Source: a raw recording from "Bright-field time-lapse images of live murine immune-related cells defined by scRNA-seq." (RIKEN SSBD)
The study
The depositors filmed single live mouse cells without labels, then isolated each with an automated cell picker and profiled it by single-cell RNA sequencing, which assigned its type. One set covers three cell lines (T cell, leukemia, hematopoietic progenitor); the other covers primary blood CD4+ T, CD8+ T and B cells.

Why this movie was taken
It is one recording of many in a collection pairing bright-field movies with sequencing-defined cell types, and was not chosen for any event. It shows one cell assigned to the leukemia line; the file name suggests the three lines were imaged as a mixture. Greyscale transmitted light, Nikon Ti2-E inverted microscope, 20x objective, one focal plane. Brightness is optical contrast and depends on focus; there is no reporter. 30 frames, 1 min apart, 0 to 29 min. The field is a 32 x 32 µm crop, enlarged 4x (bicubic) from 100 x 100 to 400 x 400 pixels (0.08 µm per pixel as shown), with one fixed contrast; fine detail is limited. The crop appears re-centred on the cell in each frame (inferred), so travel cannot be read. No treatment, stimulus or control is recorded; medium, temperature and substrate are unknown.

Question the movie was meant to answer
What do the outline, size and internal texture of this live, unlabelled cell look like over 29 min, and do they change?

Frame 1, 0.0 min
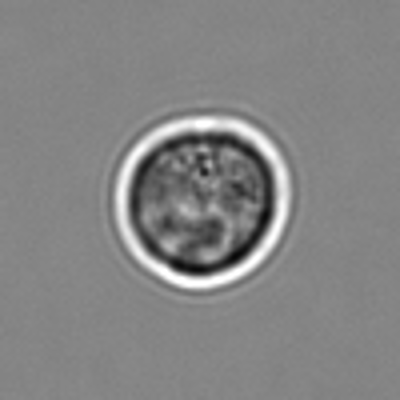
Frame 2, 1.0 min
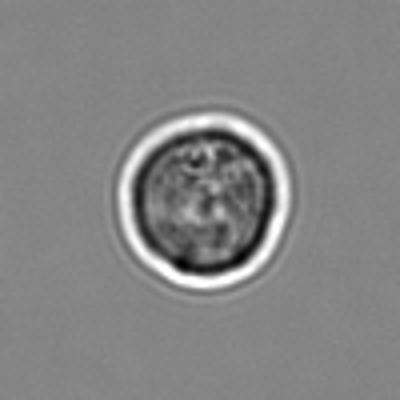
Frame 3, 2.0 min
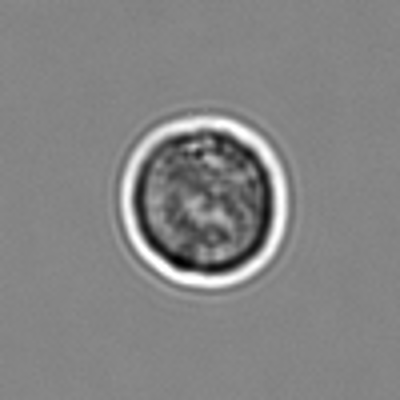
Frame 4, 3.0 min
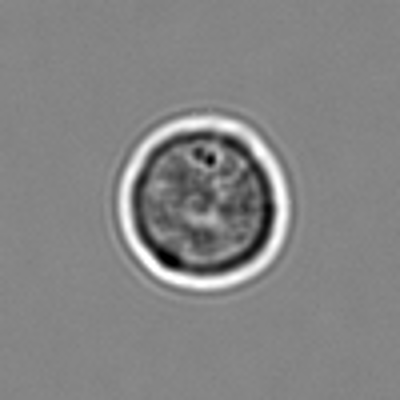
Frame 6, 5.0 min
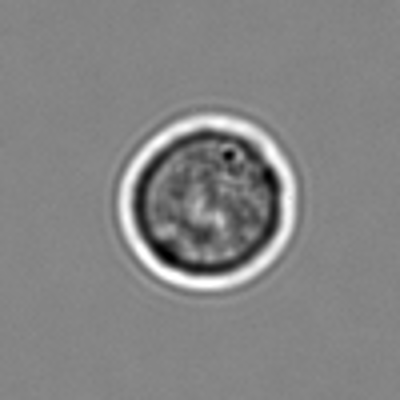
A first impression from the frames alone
Thermal rolling of a loose sphere may explain most of the motion, but the granules seem held to one side and near one depth. Seen: the granules swing roughly 10 to 25 degrees in many minutes and end about 100 degrees round the cell, with reversals (for example 14 to 16 min). Established physics with assumed inputs: a free rigid sphere 11.7 µm wide in water-like medium (about 0.7 to 0.9 mPa s, 25 to 37 C; neither is recorded) has a rotational diffusion constant near 0.001 rad²/s. That gives about 20 degrees rms per minute about each axis, and around 100 degrees or more over 29 min. Inference: both the swings and the net drift are about the size of passive rolling, so motor transport is not required for the shared turns. The puzzle is that free tumbling should also carry the granules over the top or bottom of the cell, yet a sharp granule is nearly always visible on the same side. The cell may spin about the optical axis while tilt is hindered by weak contact, sedimentation or a heavy side. This null model is missing from the notes and changes the evidence needed for transport.

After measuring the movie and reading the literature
One round cell's interior turns slowly together
In the one round mouse leukemia cell that could be measured (1 of 1), the granules and the rest of the interior turn the same way by roughly 80 to 100 degrees in 29 minutes, in smaller steps than expected for a sphere jostled by heat in water, but what turns the cell or slows it was not tested.

One round leukemia cell about 12 µm across (1 of 1 testable) carries a small group of dark granules. The first reader proposed that heat-driven rolling of a loose sphere explains their swings and drift, and found it puzzling that they stay on one side and near one depth. The cause could not be tested: there is no surface mark, control cell, bead, viscosity, temperature or 3D record.

What is seen: the granules go from about 1° to 102° clockwise in 29 min, with reversals and a step rms of 12-13°. The rest of the interior turns the same way. With the granule sector masked, the chained net turn is 88-94° (inner band 74°, outer 92°), and 78° without a mask. Simulated interiors that change without rotating never reached 78° (0 of 28). Granule transport in an otherwise still cell is therefore not enough.

The free-sphere arithmetic is correct but predicts larger granule steps, 26-33° in projection. Steps as small as those seen have P of 0.0013 or less for a free sphere in water-like medium and 0.0005-0.017 or so near a wall, depending on drag and temperature. Rolling slowed 3- to 4-fold fits (P 0.12-0.54). Viscous medium, weak adhesion or surface contact could slow it; which one is inference. The bulk step rms (10-11°) agrees but is only an upper bound, since 5 of 14 matched non-rotating simulations gave as much. Hand assignment with continuity favours small granule steps.

The side-and-depth puzzle weakens. Cluster radius falls from 4.4 to about 2 µm and the spots change optical appearance, so one depth is not shown. A span of 120° or less is uncommon for a free sphere (5-14%) but common after slowing (41-74%). A bottom-heavy cell is possible, but does not by itself reduce the steps. The tilt test from texture decay could not separate models.

Against rigid rolling, granules lead or lag the bulk by up to 37° and agree poorly step to step (r 0.12). A net of 95° or more is on the large side for slowed rolling (19-38% of runs). Active turning of the contents inside a held cell, and medium flow, remain open. Re-centring and enlargement cannot produce a net in-plane turn; focus change and one-minute sampling can affect individual granule steps.

None of the five other movies can repeat the test (0 of 5). The record does not mention rotation. The nearest opened paper says loose suspension cells float during imaging; an in-plane turn estimate for one cell is what is left. This is an ordinary confounder for organelle tracking, not a discovery.

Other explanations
1) Free, unhindered tumbling in water-like medium: granule steps too small by about twofold. About 0.03. A medium a few times more viscous would be the slowed-rolling case.
2) Near-free spin with tilt hindered by gravity or contact (first reader's proposal): about 0.15. An eccentric nucleus offset by 1 µm and 20 kg/m³ denser would give about 13 kT (assumed inputs) and limit tilt to about 23°; but unslowed spin still gives 20-27° steps (P 0.0036 or less for rms <=13°), so it also needs slowing. Radial steps do not decide: predictions run 0.18-0.45 µm with slowing, depending on starting depth, against 0.44 seen. Tilt itself was not measurable.
3) Active turning of contents or nucleus inside a held cell: would also turn interior and granules together; no surface mark, so untested. About 0.2.
4) Granule transport alone in a still cell: against, since the masked interior also turns. About 0.05 as sole cause; some own movement is possible (residual to 37°).
5) Medium flow turning the cell: untested, about 0.05.
6) Processing: the crop is re-centred, enlarged and contrast-fixed. Translation by re-centring cannot make a net in-plane turn, I re-centred on the outline, and bicubic enlargement does not rotate. One-minute sampling can hide fast back-and-forth motion, and a focus change can alter which spots are seen, so it may create some granule steps but not the bulk net turn. About 0.02 for the net turn.

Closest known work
Nearest opened: PMC6706139 (passages read). Same: untethered suspension (Jurkat) cells float freely during live imaging unless held under agarose. Differs: concerns floating out of position; the passages read do not measure rotation. Left as new: only a rotation estimate for one cell and the joint turn of its granules and interior.
PMC11536124 (passages read): non-adherent cells drift during imaging, T-cell drift is given, and droplet vortices rotate cells deliberately. Differs: driven rotation, translational drift.
PMC5323858 (opening only): suspended cells rotated by dielectrophoresis. Differs: driven.
No paper found measuring spontaneous rotation of a leukemia cell, within limited title and abstract searches.

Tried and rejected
Texture-decay test for tilt: a first run with 3 seeds seemed to favour little tilt, but with 12 seeds and added texture noise the free and hindered models overlapped the real ratios; not used. The gravity rows of a check are void because the gravity term was not passed; a check repeats them. The first spot threshold was too strict and was replaced. Single-pair bulk registration was noisy, so a chained estimate was used. My earlier reading of the bulk step rms (10-11°) as a measured rotation rate was dropped after the non-rotating control; it is now an upper bound. The earlier cut-off of 13° for the granule steps lay below the 13.3° one-spot value, so probabilities were recomputed at 13.4°. The shuffled-frame control is only 4 runs (nets 34, -10, -36, -20°; score 0.25-0.26 vs 0.38 real).

